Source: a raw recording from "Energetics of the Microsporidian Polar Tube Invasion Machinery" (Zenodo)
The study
The authors examine the energetics of the polar tube, the invasion apparatus that microsporidian spores fire during germination. For this dataset they film live Anncaliia algerae spores in media containing 0, 0.5, 1, 2, 3 or 4% methylcellulose, which raises the viscosity of the medium.

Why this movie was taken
It is one recording of many, spore 10 of the 0% methylcellulose control, collected so that polar tube firing can be compared across viscosities. There is one greyscale channel of high-speed transmitted light (exact contrast method uncertain) and no fluorescent marker; brightness reflects refraction and focus. There are 341 frames, 7.59 ms apart (about 132 per second), from 0 to 2.58 s. The field is 20.7 by 62.3 µm, at 0.0762 µm per pixel after 2x enlargement. Time 0 is only the start of the clip; the germination trigger, its timing and the temperature are not known. The authors cropped the clip in space and time around one spore; other spores or their tubes may enter the view. All frames are kept, with light smoothing and a fixed contrast curve that boosts faint detail near the background grey. Anything out of focus or outside the crop may be missed.

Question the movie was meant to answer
In medium without added methylcellulose, does the spore fire its polar tube during the clip, and if so, when, how fast, how far and along what path?

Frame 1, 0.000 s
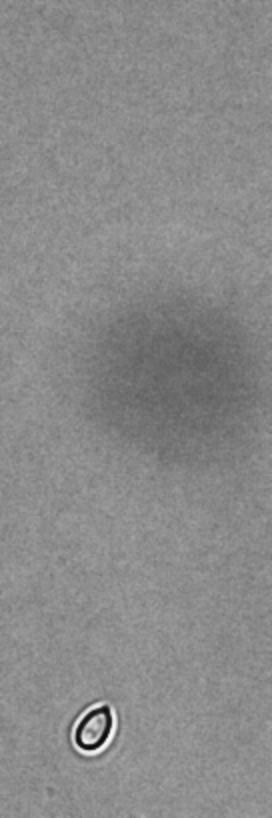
This *Anncaliia algerae* spore is an unfired, single-celled parasite built around one weapon. In microsporidia, a rigid wall of protein and chitin encloses the infectious sporoplasm, a posterior vacuole, and a polar tube that is anchored beneath the thin anterior cap and coiled around the cell's interior. On germination, internal pressure is thought to rise, probably through water influx, until the cap gives way (PMC10381864). The tube then shoots out, most likely turning inside out like a sleeve, to many times the spore's length, and the sporoplasm squeezes through it, normally into a host cell. Firing must pay for drag from the surrounding fluid and for friction and flow inside the tube. The methylcellulose series varies the external viscosity, and this control has none added.

For now the spore has no visible tube outside it, though one frame cannot tell whether it is dormant or already triggered. Its wall appears continuous, and the strongly refracting body, about 4 µm long, shows faint internal structure that cannot be assigned to coils, vacuole or nuclei. One end is drawn to a point where the bright surrounding halo thins. This is probably the anterior pole, and it could be an early bulge at the cap, but one frame cannot distinguish that from the spore's resting shape or tilt. The broad shadow farther away is out of focus and shows no connection to the spore.

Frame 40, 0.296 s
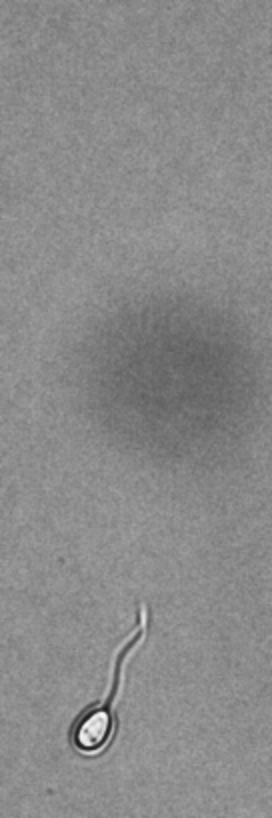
The spore is germinating: its polar tube has breached the pointed end, confirming that end as anterior. The apex first thickens into a small knob, and by 0.197 s a stub of about 1 µm protrudes. The tube reaches roughly 2.5 µm by 0.243 s and 8–9 µm along its path by 0.296 s, so its average extension speed rises from about 30 to over 100 µm/s. Probably, once the cap yields, stored pressure drives eversion, with new tube added at the tip; the tip's mechanism is not resolved here. The tube's bends suggest that its heading changes as it grows.

Before the tube emerges, the spore's interior brightens and its halo fades, mostly within the first 0.1 s. Water entering the spore could dilute its contents this way, but unfired spores in other recordings of this series change in the same manner when the focal plane moves, so this is not good evidence of swelling. Two dark spots appear toward the posterior once the tube is out, perhaps as coils or vacuole rearrange. The body does not measurably recoil, so it is probably stuck to the surface.

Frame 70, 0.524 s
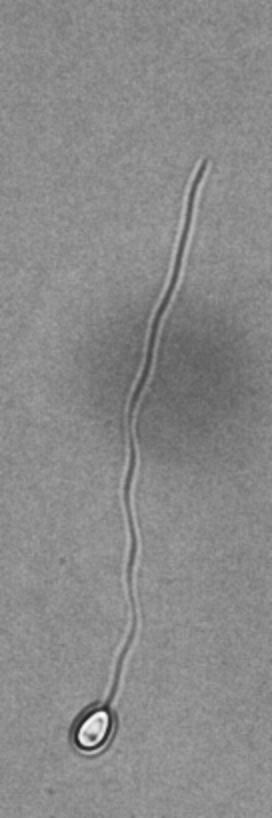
The polar tube is still firing, lengthening from 8–9 µm to roughly 43 µm along its path, about ten spore lengths. Its tip advances at about 115–145 µm/s at first, peaks near 180–190 µm/s between 0.37 and 0.45 s, then continues at about 130–150 µm/s. That slowing could mean the driving pressure is falling or resistance is growing as the tube lengthens.

Once laid down, the main bends stay in nearly the same places and soften slightly while the tip runs on. This strengthens the case for eversion, with new tube added at the tip rather than the whole shaft sliding forward. Young segments switch from bright to dark as they settle, so the tip probably advances out of the focal plane, perhaps along a loose helix.

The spore keeps its outline, as expected of a rigid wall, while its interior turns greyer and the posterior dark spots become a broader patch. Coil depletion or vacuole expansion could explain this. No cargo is visible in the tube, so sporoplasm transfer remains unseen.

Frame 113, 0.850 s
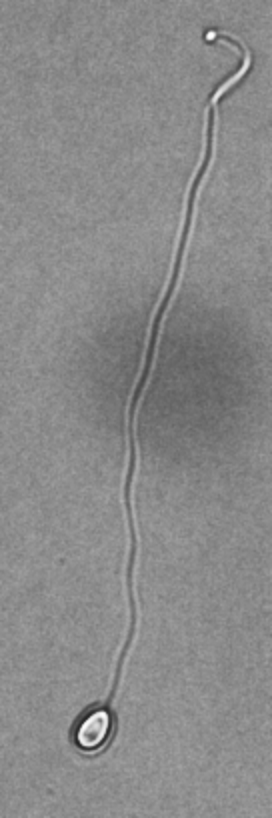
The polar tube is nearing the end of its visible extension, and material now seems to move along inside it. Faint light and dark patches run through the shaft from the spore toward the tip at roughly 100–140 µm/s until about 0.8 s, some for 20–30 µm, while the shaft itself does not shift sideways. They are probably sporoplasm in transit, since in microsporidia its transport is reported to begin once the tube is about half extended (PMC10381864). Uneverted tube sliding forward, or a ripple along the optical axis, could look similar, and no nucleus is resolved.

The tube grows from about 43 to roughly 56 µm along its projected path by 0.744 s, then shows little clear net gain. Apparent tip speed falls to about 25–30 µm/s or less as the tip becomes a bright, blurred end and turns sharply, recovers to about 50–80 µm/s, then stalls. Steep growth along the optical axis could explain part of that dip. Waning pressure or near-complete eversion could explain the later stall.

The last 8 µm bends, swings and curls into a hook. This distal part probably lies at another height and is freer to move. The compact bright dot at the tip by 0.850 s could be a tube end seen end-on or emerging cargo. The spore keeps its shape, with only subtle internal rearrangement.

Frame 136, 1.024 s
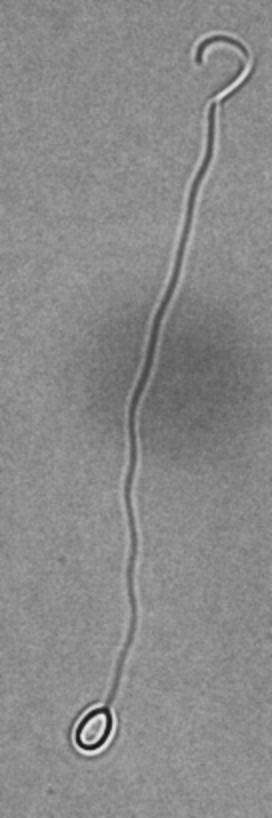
The polar tube has almost finished extending, with no sign yet of cargo at its end. The bright dot at the tip vanishes by 0.880 s, leaving a plain, curling tube, so the dot was more likely tube seen end-on than emerging sporoplasm. The hook gains roughly 2.5 µm of projected path, about half in the first 30 ms, then only creeps. Some of this gain may be hidden tube tipping into the focal plane, while the proximal shaft keeps its course. Hooked ends are known from fired *A. algerae* tubes (PMC10468886).

After about 0.965 s, the spore's bright core narrows and its rim strengthens as the shaft darkens, with little change in outline. These changes begin together, within about 15 ms, in the spore and along more than 40 µm of shaft. Sporoplasm filling the tube should instead darken it progressively outward, and to cover that length so fast it would have to move some twenty times faster than the firing tip. A shift of the focal plane is the likelier cause, because unfired spores in other recordings of this series change abruptly in the same way. The change is therefore not evidence that the spore is emptying. Transfer may well be continuing inside, as microsporidia are reported to move most sporoplasm after full extension (PMC10381864), but no discrete cargo or droplet is visible.

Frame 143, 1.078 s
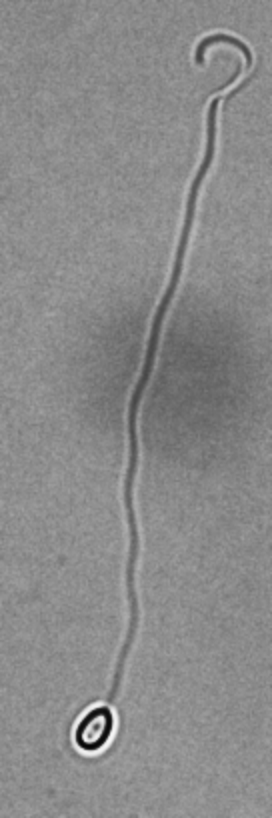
The polar tube has nearly stopped extending, and the spore shows no change that can be safely called biological. Over 54 ms, its dark rim and surrounding halo progressively strengthen, the pale core narrows, and two dark spots separate within it, clearest from about 1.06 s. The rim regains, then exceeds, the strength it had before firing and measures about the same, roughly 3.5 by 2.4 µm. This is what a continuing shift of the focal plane would produce. The spots may be real contents brought into view, perhaps membrane or the edge of a posterior vacuole, but they cannot be identified. The unchanged size fits a rigid wall that holds its shape whether or not the contents are leaving.

The shaft keeps its course, with no moving bulge to mark cargo. The hook's tip stays nearly in place while the bend behind it turns from bright to darker. Because the spore and shaft change at the same time, this also fits the moving focal plane and does not require the segment to relax or settle. No sporoplasm droplet appears at the tip.

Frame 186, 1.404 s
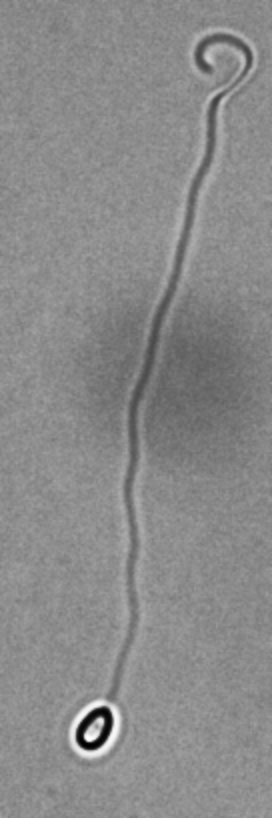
The polar tube now creeps rather than shoots. At the far end, the hook closes gradually as its tip moves inward along the curl by about 1.1 µm, or 3–4 µm/s, a few percent of the firing speed. Residual pressure may still be everting a little tube, but a hidden end settling into focus would look similar. The shaft keeps its course, with no travelling bulge and no sporoplasm droplet, so cargo delivery remains unseen.

The spore's interior appears more uniform. The posterior dark spot fades first, mostly by about 1.24 s, and the anterior one shrinks to a faint trace by 1.404 s, leaving a paler, slightly narrower core. The rim and halo continue to strengthen in the same smooth, slowing course that began near 0.97 s, so the tail of the focal shift probably explains much of this, along with the broader, softer look of the tube's base. Loss of sporoplasm, or a posterior vacuole filling the emptied space, could add to it but cannot be separated. The wall keeps its shape.

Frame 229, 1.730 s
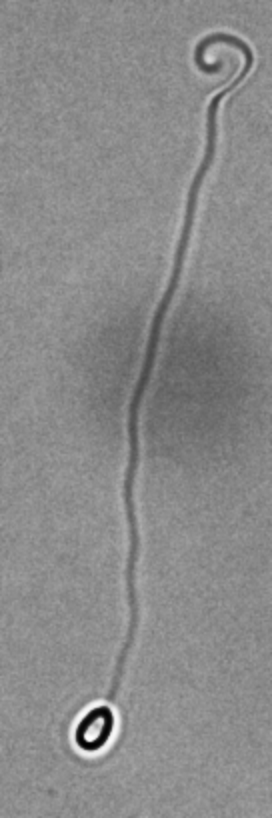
The fired polar tube is still creeping at its far end, at about the same pace as before, while the rest of the system has nearly come to rest. The tip continues inward around the hook by roughly 1 µm in 0.33 s, about 3 µm/s, closing it into a tighter spiral. The outer part of the hook hardly moves, so the tube seems to lengthen along an existing curve rather than the whole hook winding up. The steady pace fits residual pressure everting a little more tube, but a hidden end sinking into focus, or a short flexible end relaxing into a curl, remains possible.

Within the spore, the anterior dark trace fades a little further and the posterior core looks smoother, while the wall keeps its shape. Any remaining rearrangement of the contents is therefore slight. The shaft shows no travelling bulge and the tip no sporoplasm droplet, so cargo delivery is still not shown.

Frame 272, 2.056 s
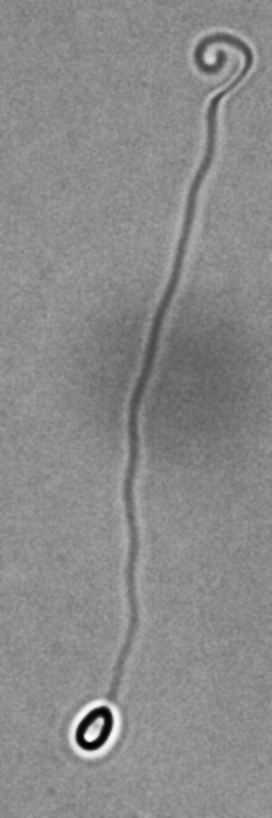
The spore body has come to rest, while the far end of its polar tube still creeps inward. Over 0.33 s the tip advances by roughly 0.9–1 µm around the inside of the spiral, about 3 µm/s, with no clear slowing since the last interval. The outer turn and the shaft keep their course, so the added length follows the curl already laid down. Because the spore's optical appearance stays nearly steady, a moving focal plane is unlikely to create this creep. It again fits slow residual eversion, though a short hidden end settling into focus would look the same.

The spore's wall, core and faint anterior trace are essentially unchanged, so no further rearrangement of its contents can be seen. That stillness does not rule out eversion or internal flow. Microsporidian tubes are 0.1–0.2 µm wide and can stretch to about 0.6 µm around cargo (PMC10468886), so filling another micrometre would take at most a few percent of the spore's volume. No travelling bulge or sporoplasm droplet appears, so cargo delivery remains unseen.

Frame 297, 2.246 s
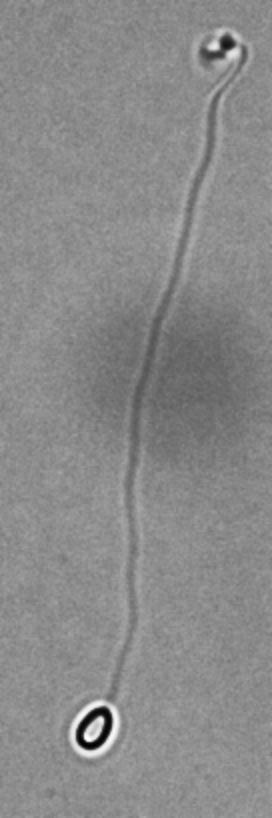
The parasite now appears to be delivering its cargo: a strongly refracting body emerges from the curled polar tube, the first good evidence of sporoplasm release in this movie. The tip first creeps round until the curl closes against the outer turn at about 2.16 s. A small dark spot marks the same place by 2.18 s, becomes a compact body about 1 µm across by 2.216 s, and is a lobed mass about 2–3 µm wide by 2.246 s. As it swells, its densest part moves 1–1.5 µm along the hook toward the shaft within about 25 ms and the outer turn draws in, so the tube end may already be shortening or being pulled. A tube end seen end-on would not easily explain this growth.

The shaft becomes paler and thinner, mainly after 2.216 s. It reaches about half its loss near 2.24–2.25 s at every level, so no trailing edge of cargo is seen; pressure loss and narrowing of the whole tube may accompany discharge. The spore's rim and halo weaken slightly from about 2.06 to 2.18 s, probably another small focal shift, but hold steady while the shaft pales, so the paling is probably real. Emergence therefore lags the main extension by over a second. A membrane around the mass is not resolved.

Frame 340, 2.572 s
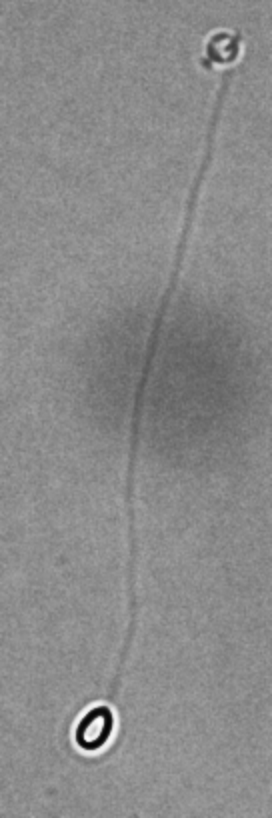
The parasite appears to be finishing cargo delivery: the mass at the tube's end rounds from a lobed, dense body into a ring-like droplet about 2.5–3 µm across, as expected of a sporoplasm settling into a sphere. It lightens mainly by 2.352 s, perhaps as it spreads or takes up water, though a focus change could contribute. Small projections remain at its edge, possibly tube or uneven sporoplasm, and its membrane and nuclei are not resolved.

The shaft thins and pales sharply by 2.299 s, then changes little, so most dense material has probably left it. The last bend straightens and the outer turn disappears, while the droplet stays nearly in place. In other recordings of microsporidia, the tube shortens after expelling cargo (PMC10931468; PMC10468886). Shortening would fit here, because only about 50 µm of tube now reaches the droplet where about 60 µm was visible before, but the droplet may hide several micrometres. The spore's outline and core barely change; the rigid shell is probably largely emptied, although its appearance does not show this.

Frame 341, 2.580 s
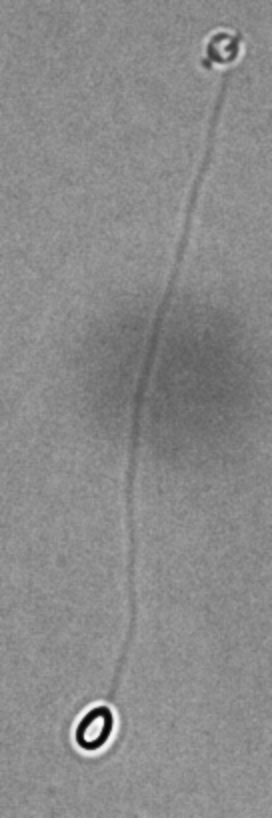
The system does not visibly change in this last 7.6 ms. The spore, the emptied-looking tube and the droplet at its end all hold their shape and position, and the slightly clearer tube base is within frame-to-frame flicker. So short an interval can rule out rapid movement but not slow creep: the visible transfer has settled, but a later trickle or tube shortening could be missed.

The spore has therefore fired in medium without methylcellulose. Its tube broke through the apex by about 0.2 s, did most of its extending within roughly 0.6 s at a peak near 180–190 µm/s, and followed a gently bent path ending in a curl. Patches moving along the shaft between about 0.5 and 0.8 s suggest that contents were already in transit while the tube was still extending. The probable sporoplasm emerged only at about 2.2 s and now rests some 50 µm from the spore. Fast eversion and later cargo release thus appear as separate phases, although the pressure driving each was not measured.

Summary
The microsporidian spore is a pressurised shell that everts a coiled tube and sends its sporoplasm through it. This pressure and eversion mechanism is known from other work and was not measured here. The spore was unfired at 0 s, and the tube broke through the pointed anterior end by about 0.2 s. It reached 43 µm by 0.524 s and about 56 µm by 0.744 s. Laid-down bends largely stayed put while the tip advanced, which supports growth at the tip. From about 0.5 to 0.8 s, faint patches ran along the shaft toward the tip at roughly 100–140 µm/s, probably contents in transit. Near 0.97 s the spore and the whole shaft changed appearance together, most likely because the focal plane moved, so this does not show the spore emptying. The far end then crept inward along a curl at a steady 3 µm/s or so. A dense body appeared at the tip by 2.18 s, grew to 2–3 µm by 2.246 s and rounded up, while the shaft thinned and paled. This is probably sporoplasm leaving the tube. The rigid wall showed no lasting change of shape.

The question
Yes, the spore fires its tube. The movie answers this clearly for occurrence, timing and projected path, but only partly for true speed and length. The spore is unfired at 0 s, and the tube is visible by 0.197 s. The tip peaks near 180–190 µm/s at 0.37–0.45 s, averages roughly 100 µm/s until 0.744 s, then slows. The path is gently bent and ends in a hook (0.850 s) that tightens into a spiral (1.404 and 2.056 s). Projected length reaches roughly 60 µm, but tilt and the hidden tip make this uncertain. The frame at 2.580 s shows the probable sporoplasm about 50 µm from the spore. One spore cannot show an effect of viscosity.

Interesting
1. Contents seem to move along the tube from about 0.5 s, yet cargo emerges more than a second after fast extension ends. Other work reports transport beginning at about half extension, and nuclei pausing about three-quarters of the way along, perhaps behind a closed tip (PMC10381864). Here the body appears just after the slowly creeping tip closes its curl, which would fit late opening of the tip. The delay is clear, but its cause and the identity of the moving patches are not. Fluorescent labelling of nuclei and tube wall in the same spore would locate the cargo during the pause.

2. The shaft loses its smaller bends and the outer curl disappears after cargo release, and the shaft pales almost at once along its length. Emptying may let an elastic tube wall narrow, shorten or straighten. I am confident of the straightening and moderately confident of shortening, since the droplet may hide tube. Three-dimensional imaging of a labelled tube would measure its length and width.

3. The droplet, 2.5–3 µm across, would hold about 8–14 µm³ if spherical, similar to a rough 10 µm³ for the whole spore. The sporoplasm may take up water on exit, or may be flattened and enlarged by blur. Confidence is low. Membrane labelling, volume imaging and media of different osmolarity would distinguish these.

